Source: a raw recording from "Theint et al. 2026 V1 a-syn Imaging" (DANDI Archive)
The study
The authors inject alpha-synuclein pre-formed fibrils, which seed aggregates in neurons, or a control solution into primary visual cortex (V1) of Thy1-jRGECO1a mice. They image the awake mice through a cranial window over the following months, to ask how cortical alpha-synuclein pathology affects spontaneous and visually evoked activity.

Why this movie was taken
It is one of many recordings across mice, months and conditions (black screen or drifting gratings), and was not chosen for what it shows. The mouse is awake and head-fixed before a black screen, 1 month after injection; the file does not say which injection it got. Two-photon imaging in the upper layers of V1, exact depth not given. Left: jRGECO1a fluorescence (red indicator shown in grey), brighter when neurons and their processes fire; it does not report aggregates. Right: same field, dF/F above each pixel's 30th percentile in this clip, 0% black to +99% white; faint flickering grain is photon noise. Pixels are 1.1 µm. The 150 frames cover 59.6 s of a longer recording, each averaging 4 raw frames taken at 10 Hz (0.4 s per frame), so faster events are blurred. Frames are rigidly aligned and smoothed; motion in depth remains, and bleaching is uncorrected.

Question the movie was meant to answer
Without a visual stimulus, which cells or processes in this field change in brightness, when, how often, and are any changes shared?

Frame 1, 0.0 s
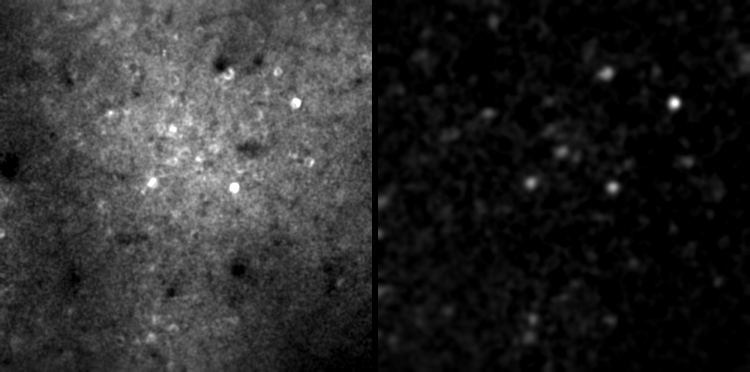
Pyramidal neurons in the upper layers of V1 are firing sparsely, without visual drive. Thy1 expression puts jRGECO1a mainly in excitatory neurons, where spikes open voltage-gated calcium channels and calcium brightens the indicator. After a visual response its signal halves within about 0.1-0.2 s in Thy1-jRGECO1a V1 and 0.4 s with viral expression (PMC6181368, PMC4846379), so each rise reports very recent spikes, and one lasting a second or more implies continued firing. Several somata appear as rings because the indicator is largely kept out of the nucleus. The haze between them is neuropil, the pooled dendrites and axons, and the dark gaps are probably blood vessels. Recurrent, thalamic and arousal-related inputs can drive these cells without a stimulus. The experiment asks whether seeded alpha-synuclein alters that activity, but this mouse's injection is unknown and aggregates are not reported.

At this moment one compact soma is far above its own low level, near the top of the dF/F range. Four others, including a ring-shaped cell beside a dark vessel-like gap, are moderately raised, while most of the field and its neuropil stay near baseline. Some bright cells owe part of their brightness to a high resting signal, perhaps from strong expression or the lysosomal accumulation known for this indicator (PMC4846379). One frame cannot show whether these elevations are rising or decaying, nor whether their overlap is shared input, chance or slight movement in depth.

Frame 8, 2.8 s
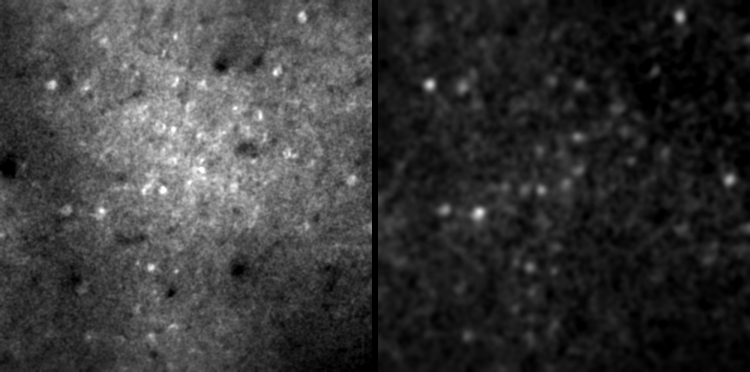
Activity passes through a changing subset of V1 neurons rather than staying in one group. The compact soma that was brightest at the start falls to about a quarter of its peak by 0.4 s and is near baseline by 0.8 s, so its firing had probably stopped. A soma at the field's upper edge is then already at the top of the dF/F range and stays there until 2.0 s before dimming, which needs continued spiking in an indicator this fast. Two central somata rise together from 0.4 s, are strong from 0.8 to 1.6 s, and weaken from 2.0 s, one faster than the other. A neighbouring close pair peaks around 1.6 s and also fades, so this small group overlaps in time, perhaps through shared recurrent input, though chance is possible.

By 2.8 s those central cells are weak, the upper-edge soma is only moderately raised, and a different, scattered set is active. Neuropil brightens over the whole field in the last 0.4 s, most on the left side, so broad input may be building. The single-frame drops do not need special explanation, since calcium signal can largely clear in that time; the resting profiles change gradually, so slow movement in depth may add to the turnover.

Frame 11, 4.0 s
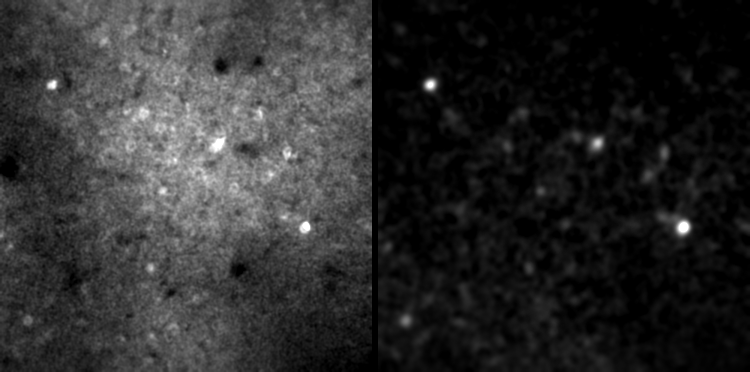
A field-wide rise in pooled activity peaks and collapses, leaving a few strongly firing neurons. Neuropil reaches about 12% dF/F at 3.2 s, in every part of the field, and is down to about 3% by 4.0 s, as expected if broad recurrent or arousal-related input briefly drove many dendrites and axons. A soma in the lower right begins rising during that peak, reaches the top of the dF/F range by 3.6 s and stays there at 4.0 s as the neuropil falls, so its continued spiking outlasts the shared event. Weaker structures touching it peak with it and then fade; they may be neighbouring cells, its own dendrites or blurred signal from the soma. A soma in the upper left, already active at 2.8 s, strengthens and remains high, probably through repeated spikes.

Other cells take separate turns: a ring-shaped soma to the right of the central vessel-like gap peaks at 3.2 s and declines over 0.8 s, slower than the indicator alone, so its firing probably tapered, while a soma on the gap's other side is faint at 3.6 s and strongest at 4.0 s. These staggered courses argue against one event driving all these cells. Many small resting profiles also change gradually, so movement in depth may contribute.

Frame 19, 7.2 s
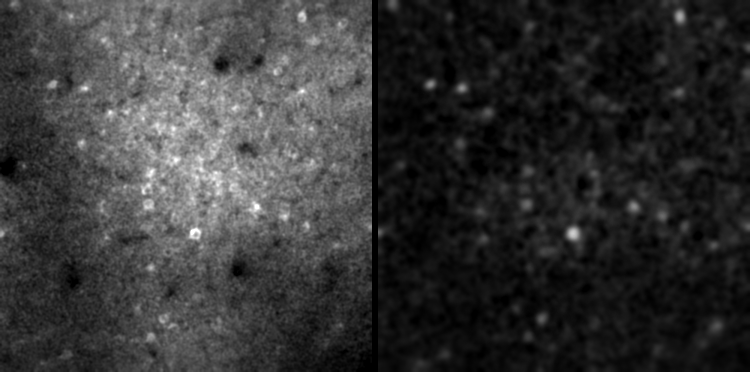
The sustained firing ends and diffuse network activity returns. The lower-right soma stays at the top of the dF/F range through 5.2 s, then sinks over the next 2 s; the indicator clears several times faster, so spiking probably tapered rather than stopping at once. The soma beside the vessel-like gap fades from 4.0 s. The upper-left soma dips at 5.6 s, recovers to near its maximum at 6.0 to 6.4 s and is only moderate by 7.2 s, so it kept firing longest, probably in at least two bouts. Meanwhile, a pair of somata in the upper right is raised at 5.2 s and a cell below them peaks at 6.4 s, again in staggered turns.

By 6.8 s the neuropil, near baseline at 5.2 to 5.6 s, is brighter across the field, and a ring-shaped soma appears strongly at 7.2 s. Broad recurrent or arousal-related input could raise many processes at once. However, many small resting profiles swap identity between 6.4 and 7.2 s and the filled cell by the gap vanishes, so a shift in depth probably contributes.

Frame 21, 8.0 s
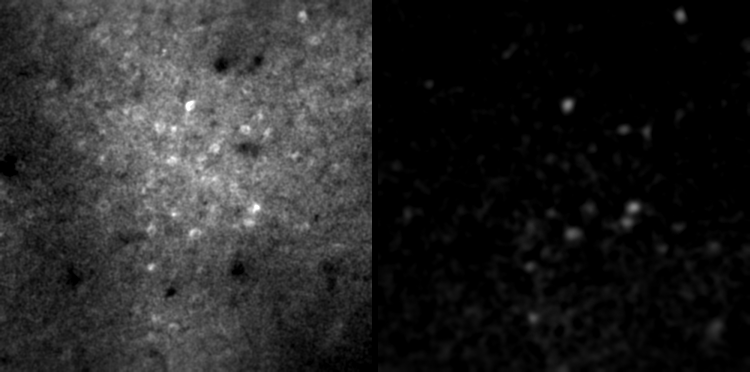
The brief rise in diffuse activity subsides, and firing is again confined to scattered neurons. The ring-shaped soma bright at 7.2 s peaks at 7.6 s near the top of the dF/F range, then drops to about a third of that by 8.0 s, so its burst probably ended; an indicator that halves in a few tenths of a second can fall this fast without any movement.

Other neurons follow different courses. A filled soma in the upper centre, at the position of one of the central cells active from 0.4 to 1.6 s, appears within one frame at 7.6 s and holds at 8.0 s, probably through continued spiking. Of two adjoining somata right of the ring cell, the upper holds steady while the lower emerges only from 7.6 s, so any shared local input did not start them together. The soma near the upper right edge is still raised at 8.0 s but has been weakening since 7.2 s.

Neuropil returns to baseline in the upper field but keeps a faint signal below. Reduced pooled input could explain this, but resting profiles and a vessel-like gap also change sharpness, so a tilt or depth shift remains possible.

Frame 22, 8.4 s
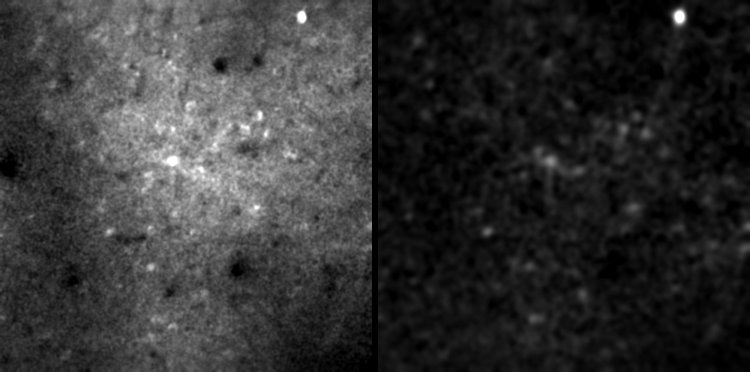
One neuron fires strongly as pooled activity returns across the field. The soma near the upper right edge, moderately raised until now, jumps to the top of the dF/F range within one 0.4 s frame, probably because a burst adds calcium to what earlier spikes left. Neuropil rises in the same step from baseline to about 7% in all parts of the field, so the quiet at 8.0 s was brief and this neuron's burst coincides with renewed broad input, or with a change in depth.

The filled upper-central soma and the ring-shaped cell each lose about half or more of their signal, and one right-hand neighbour of the ring cell weakens, as expected if their spiking paused. Many resting profiles change too, so the tissue may also have shifted in depth.

A central soma is now moderately raised, with a thin strand below it and a curved one reaching toward another small profile. These may be its dendrites filling with calcium, or processes brought into focus.

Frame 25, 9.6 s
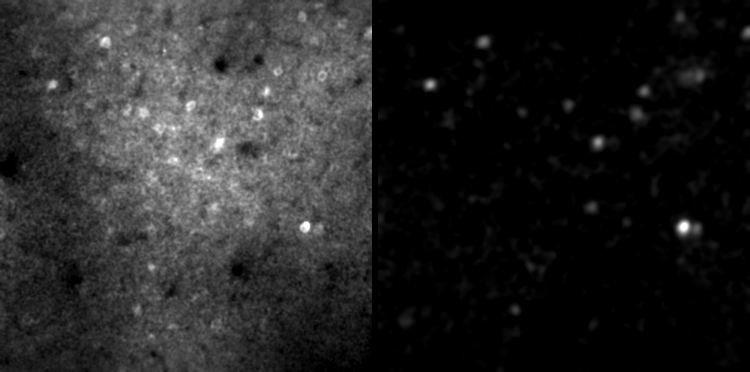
One neuron takes over as the strongest source of activity as the pooled signal quiets. Neuropil stays up until 8.8 s and is back at baseline by 9.6 s. The soma near the upper right edge fades from its 8.4 s peak to a faint ring by 9.6 s, so its burst ended. Meanwhile a lower-right soma emerges as a ring at 8.8 s, reaches the top of the dF/F range at 9.2 s and stays high, consistent with a burst or continued spikes; it lies where the cell active from 3.2 s was. A weaker profile touching it appears clearly only at 9.6 s, suggesting a neighbour with its own timing.

The soma beside the vessel-like gap appears at 9.2 s, as one in the upper left, already raised at 8.8 s, strengthens; another upper-left soma follows at 9.6 s. Shared input is possible, but these are cells seen between 3.6 and 6.4 s, and the resting profiles around them return toward their pattern of that time. The imaging plane has therefore probably moved back toward its earlier depth, which would bring the same neurons into view together. The strands seen at 8.4 s vanish within one frame, which either brief focus or fast-clearing dendritic calcium could explain.

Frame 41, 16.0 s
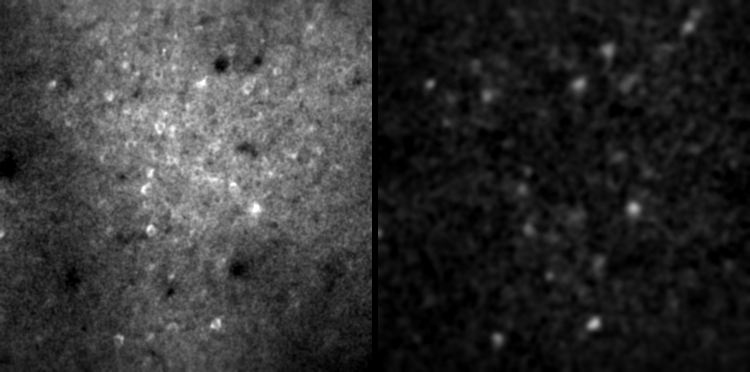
Pooled activity falls to its lowest level so far, then returns unevenly. From 10.4 to 11.2 s the neuropil is at its floor and nearly every soma is quiet, including the strong lower-right one. An upper-left soma stays faintly raised. Less shared recurrent or arousal-related input could silence the network this way, though an unfavourable depth could also contribute.

Neuropil signal returns first in the lower right at 11.6 s, is field-wide but weak by 12.0 to 12.8 s, drops to a second near-silence at 13.6 s, and climbs from 15.2 s to be raised across the field at 16.0 s. The strongest soma of the first return, in the upper left, is near the top of the dF/F range at 12.0 and 12.4 s and weak by 13.2 s. A second soma below it is strong at 12.4 and 12.8 s, falls to weak at 13.2 to 13.6 s and recovers at 14.0 s, so its firing or visibility was interrupted. The left-edge soma goes from undetectable to the top of the range at 14.0 s, when neuropil is low, so individual neurons do not simply follow the pooled signal.

Three right-hand cells seen at 12.8 s are weak or absent at 14.0 s and back at 14.8 s, and resting profiles change at the 13.6 s low, so a depth shift and return explains this as well as shared firing. At 16.0 s a soma below centre, moderate at 12.8 s and undetectable at 14.0 s, is strong.

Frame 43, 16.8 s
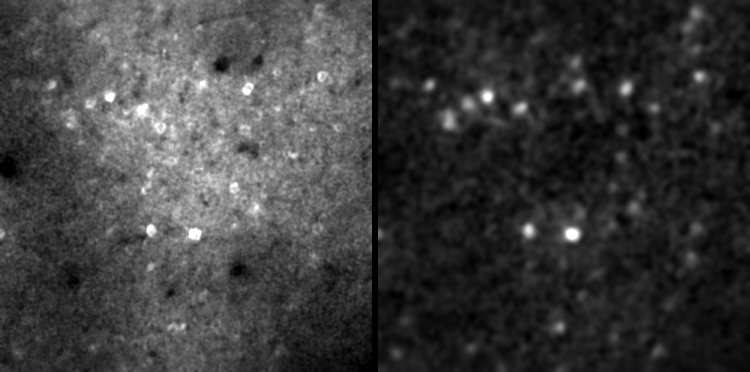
Several neurons become active together as pooled activity climbs across the whole field. Neuropil rises over both steps, from about 7% at 16.0 s to 11% at 16.8 s, and is similar in all parts of the field, so this looks like one broad wave of recurrent or arousal-related input that recruits a subset of cells. Two neighbouring somata below the centre strengthen over both 0.4 s steps: one is barely above its surroundings at 16.0 s and reaches the top of the dF/F range by 16.8 s, while its left neighbour roughly doubles. These stepwise rises fit continued spiking, and shared local input could explain their timing. In the upper left, one already raised soma strengthens sharply at 16.8 s as three others join it, one at 16.4 s and two at 16.8 s. A soma below the paired dark gaps brightens at 16.4 s and persists.

Recruitment is selective: two strong lower somata become weak within one frame, and the bright soma right of centre fades by 16.8 s. The indicator clears fast enough for these losses to be pauses in firing. The resting profiles are steadier across these frames than through most of the clip, so a depth shift is a less likely cause of the synchrony.

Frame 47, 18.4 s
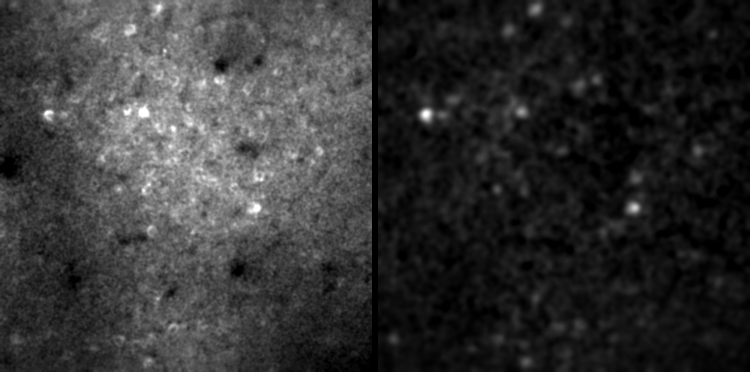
The group active at 16.8 s falls silent within 0.8 s, and a sparser set replaces it while pooled activity stays high. The two somata below the centre drop by about half by 17.2 s and are faint or lost by 17.6 s, a pace expected when spiking stops and calcium clears. A third soma to their left appears at 17.2 s, then dims over the next two frames. The strongest upper-left cell and the soma below the paired dark gaps persist through 17.2 s but are nearly lost at 17.6 s. The indicator can fall this far in one frame, and resting profiles stay fairly constant, so their firing probably stopped.

Near the left edge, two neighbours are raised at 17.6 s and weaken at 18.0 s, then only the outer one jumps to strong signal at 18.4 s, which favours its own burst over a shared drive. A filled upper-left soma, probably one raised at 16.8 s, returns at 18.0 s beside a neighbour that fades first. A right-of-centre soma brightens again at 18.4 s. Neuropil remains at roughly 7 to 9% across the field throughout, so the broad input that began by 16.0 s continues even as the individual neurons it may drive change.

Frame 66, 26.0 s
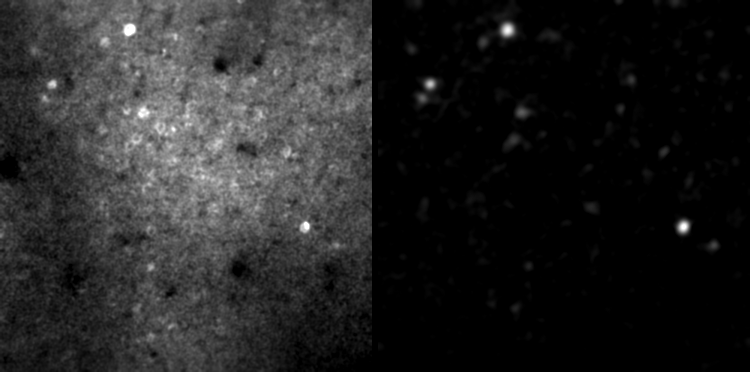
Strong firing moves between small sets of neurons while the long-raised pooled activity ends and sinks to a very low level. Neuropil stays at about 6 to 9% until 20.4 s, so the shared rise lasted over 4 s. At 19.6 s two neighbouring somata below the paired dark gaps and an adjoining upper-left pair are active, perhaps through shared input. By 20.8 s neuropil is near baseline and these cells are weak or undetectable.

As neuropil briefly returns, a lower-left soma reaches the top of the dF/F range at 22.0 s with a strong right-hand neighbour. A soma just above the central vessel-like gap is at the top at 22.4 and 22.8 s. It is at about 40% by 23.6 s, slower than the indicator clears, so its firing probably tapered. By then two neighbours are strong, and a soma below the gap and one toward the right edge are at the top of the range. The sequence could reflect local recurrent excitation or chance.

By 25.2 s nearly all somata are quiet. At 26.0 s neuropil falls to baseline, yet an upper-left soma, one near the left edge and one in the lower right are strong. The last two were also strong together around 4 and 9.6 s, and the resting profiles change markedly between 24.4 and 26.0 s, back toward an earlier pattern. The imaging plane probably returned to a depth where these cells are seen, so this is only weak evidence that they fire independently of the field.

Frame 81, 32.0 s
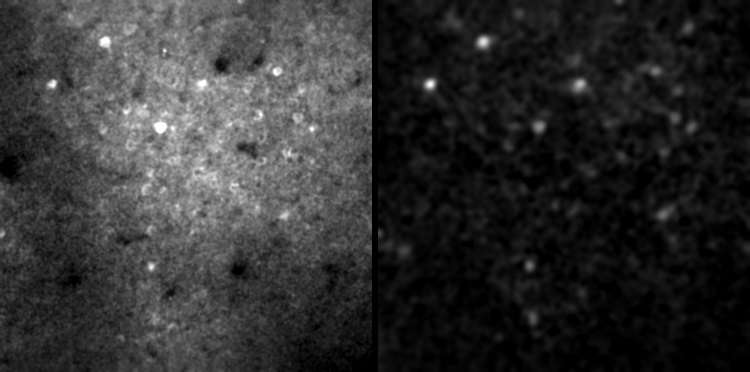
Activity in the field sinks into a shared quiet period and then recovers. The upper-left soma is lost by 27.2 s and the lower-right one by 28.0 s. From 28.0 to 28.8 s almost every soma and the neuropil are at or below baseline, the broadest silence so far. Reduced recurrent or arousal-related drive could quiet the network this way. The resting rings and vessel-like gaps remain visible and the resting profiles are steady as the silence sets in, so loss of focus is a poor explanation.

Recovery is uneven. By 29.2 s the left-edge soma is active again, rising from near zero in one 0.4 s step, and it stays raised to 32.0 s, dipping around 30.8 s. Faint neuropil gathers mainly in the upper left by 29.6 to 30.0 s, when another upper-left soma also fires. A central soma, visible as a ring through the silence, is raised at 30.0 and 30.4 s, lost at 31.2 s and raised again at 32.0 s, which favours separate bouts of spiking. By 32.0 s neuropil is modestly raised across the field as several scattered somata are active, consistent with shared input. Resting profiles change around 29.2 s and again from 31.6 s, so small depth shifts may contribute to which cells appear.

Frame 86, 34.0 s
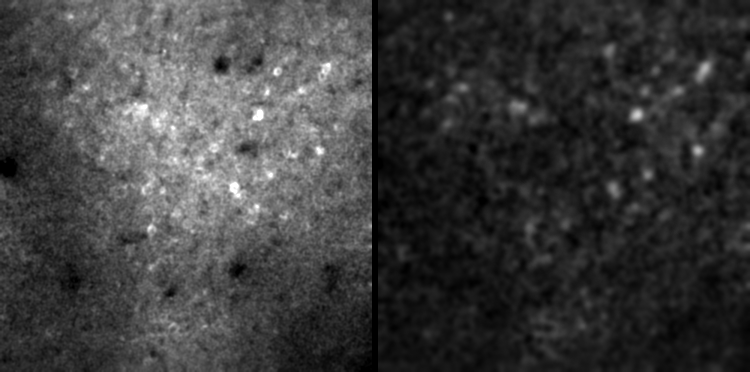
Pooled activity dips and then returns as a broader wave, so the recovery seen at 32.0 s was not sustained. Neuropil falls to near its floor by 32.8 s, and the upper-left and central somata fade with it. Even so, a soma right of the vessel-like gap is strongest at 32.4 s and stays moderately raised through 33.6 s, probably through repeated spikes, while one below it is strong only at 32.4 s. Individual cells thus again fire against a quiet background, although resting profiles change around 32.8 s and depth may affect what is seen.

Neuropil recovers to about 5% by 33.6 s and then more than doubles to about 11% at 34.0 s, raised in every part of the field and most in the upper right, where several scattered somata are also active. One above and right of the gap was weak from 33.2 s and now strengthens sharply, so its firing began before this wave peaked. Shared recurrent or arousal-related input could recruit the rest. Recruitment is selective: the soma right of the gap sinks almost into the raised neuropil in the same frame, a fall that a pause in spiking can explain. A depth shift may add to the change of cells.

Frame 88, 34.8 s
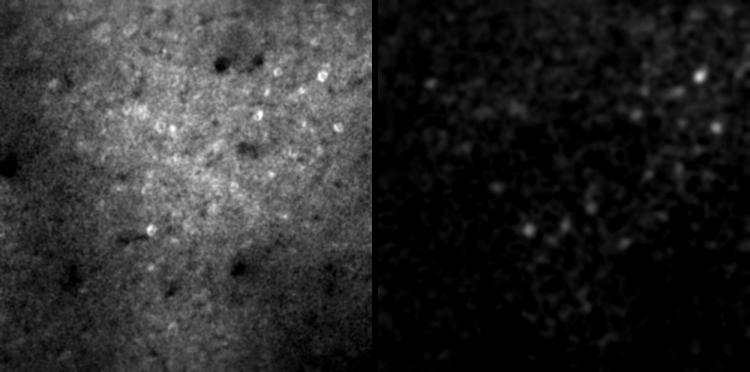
The broad wave ends within about 0.8 s, and the network returns to sparse firing. Neuropil is nearly halved at 34.4 s and by 34.8 s is near its floor over the lower field, with only faint signal left above, so pooled input probably dropped. The soma above and right of the vessel-like gap falls by about half at 34.4 s and changes little by 34.8 s, so a burst probably gave way to weaker firing.

Other neurons do not follow the wave. A soma beside a lower-left vessel-like gap keeps its signal, and so stands out more, while neuropil falls around it, which favours its own continued spiking. Near the upper right edge, an elongated pair of profiles weakens at 34.4 s, then one compact soma there is strong at 34.8 s. Below it, one soma is nearly lost at 34.4 s, while a different one, weak at 34.4 s, strengthens at 34.8 s. The indicator is fast enough for these to be separate bouts of firing, and the resting profiles are steadier than usual over these frames, so a depth shift is less likely to be the main cause.

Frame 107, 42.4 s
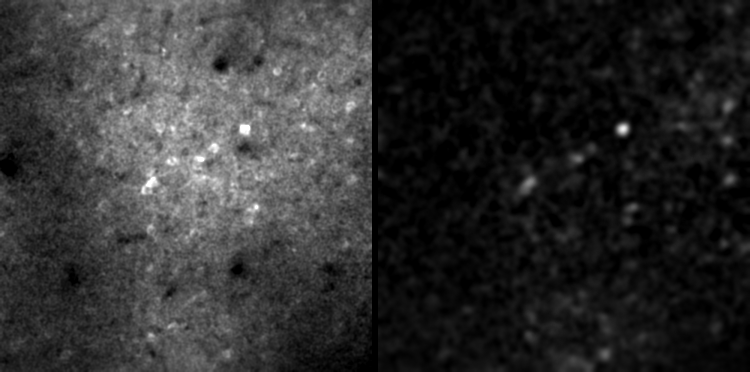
Firing stays sparse and passes between small groups of neurons, with no strong field-wide wave: neuropil never exceeds about 5%. The soma beside the lower-left vessel-like gap is strong by 36.0 to 36.4 s, joined by one above it. It fades by 38.4 s, is at its strongest at 38.8 s, dims by 39.6 s and rises again at 40.4 s, when neuropil is low, which suggests three bouts of spiking independent of the pooled signal. The most intense event of this stretch is brief: a left-hand soma is at the top of the dF/F range at 35.6 s, weak the frame before and down to about a third the frame after, as expected from one short burst.

A soma right of centre in the lower half is strong at 38.0 s and raised again at 40.0 s, while an adjoining pair below the paired dark gaps is clearest around 39.6 to 40.0 s, with slightly brighter neuropil. At 41.2 s most cells are quiet, yet a soma near the lower edge, also raised around 37.6 s, fires strongly and peaks at 41.6 s. At 42.4 s a soma just above the central gap is strong after rising for about a second, probably the cell that burst at 22.4 s. Several somata to its lower left are raised with it, perhaps through shared local input, though a small depth shift could also add to this set. Neuropil returns weakly.

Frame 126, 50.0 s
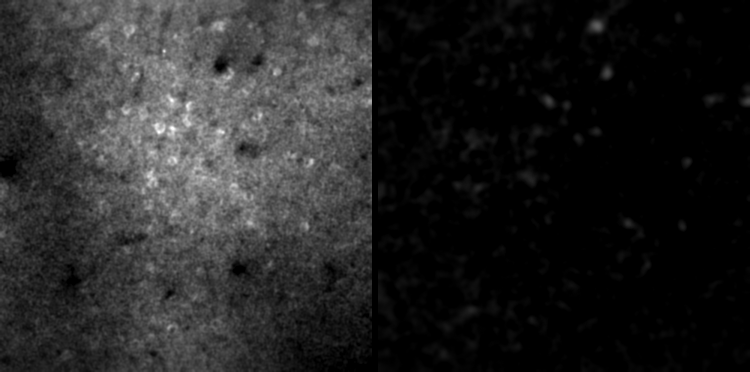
Firing passes between individual neurons through two modest shared rises before the network settles into another quiet period. The soma above the central vessel-like gap weakens from its 42.4 s peak, is raised again at 43.6 s, is near baseline from 44.0 s, returns at 46.4 s, peaks at 46.8 s and is weak by 47.6 s, so it fires in separate bouts. A soma near the right edge follows a partly similar course: it is raised at 42.4 and 43.6 s, undetectable at 44.8 s, strong at 46.4 s and lost by 47.6 s. A second right-hand soma reaches the top of the dF/F range at 46.8 to 47.2 s. Shared input could link them, but when a different right-hand ring is strong at 44.8 s a depth shift fits too.

At 44.0 s neuropil rises to about 7% across the field as a soma under the paired dark gaps and a cluster to the right are active, then falls to near baseline in one 0.4 s step. A similar rise follows at 46.8 s. Resting profiles change around 44.0 s, so depth may contribute to that first change of cells.

At 48.8 s a left-central soma fires strongly; by 50.0 s it is a ring near baseline, as its firing tapered. Neuropil falls at 47.6 s, mainly in the lower right, partly returns at 48.0 and 49.2 s and is near its floor at 50.0 s. Many sharp resting rings remain then, so reduced pooled drive is more likely than lost focus alone.

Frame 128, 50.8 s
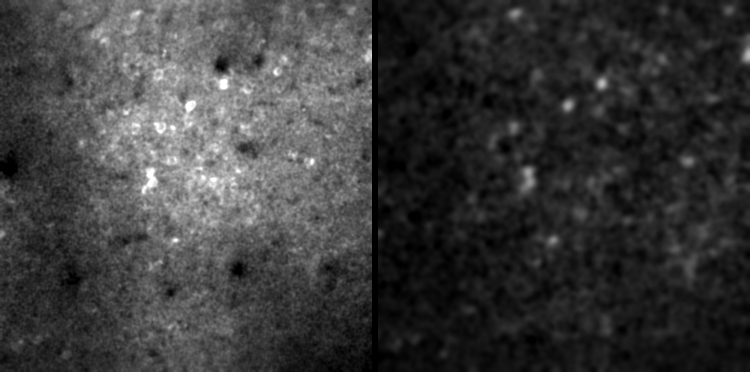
A shared rise in activity ends the quiet period. Neuropil is near its floor at 50.0 and 50.4 s and is raised to about 10% across the whole field at 50.8 s, so nearly all of the increase falls within one 0.4 s step. That speed and breadth fit synchronous recurrent or arousal-related input to many dendrites and axons; neuropil in V1 is known to fluctuate coherently over at least 200 µm (PMC5519560).

Several neurons rise with it. One soma just below the paired dark gaps and another to its lower left are faint at 50.4 s and strong at 50.8 s. Their spiking therefore probably began as the wave was starting and then intensified. A left-central cluster of touching profiles also goes from faint to strong, and a soma at the right edge is strongly raised.

Recruitment is selective: two central somata, modestly raised at 50.4 s, do not brighten further and so sink into the raised neuropil at 50.8 s. They probably received little of the drive. Many resting profiles change in the same step, which may be the wave itself reaching small processes or a depth shift.

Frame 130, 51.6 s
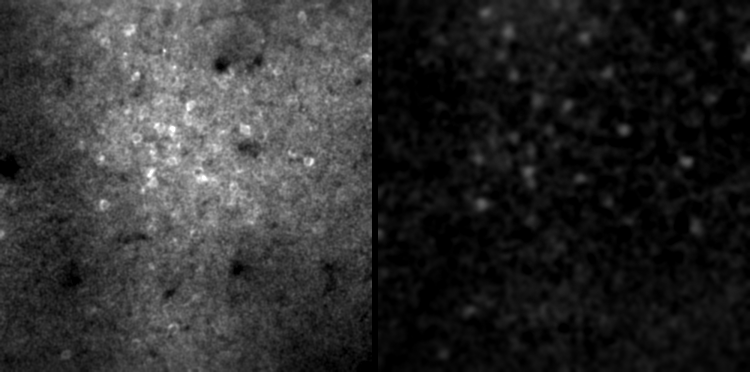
The shared wave fades over 0.8 s but does not vanish, and the network returns to weak, scattered activity. Neuropil falls from about 10% to 7% at 51.2 s and 4% at 51.6 s, still a little above its level before the wave, so the strong pooled recurrent or arousal-related input was brief and its tail slower.

Neurons leave the wave at different times. The soma to the lower left of the paired dark gaps fades over both steps, more slowly than the indicator alone, so its firing probably tapered. In the left-central cluster, one soma reaches near the top of the dF/F range at 51.2 s, and a soma below centre also strengthens then, so their firing outlasted the pooled peak. By 51.6 s the first is weak and the second nearly lost.

A soma just above the central vessel-like gap keeps a modest signal over both frames and stands out more as the neuropil falls; it is probably the cell that was strong at 42.4 s. The soma directly below the paired gaps is nearly lost in one step, which an indicator this fast allows once spiking stops. The resting profiles are steadier here than through most of the clip, so depth is a less likely cause of this turnover.

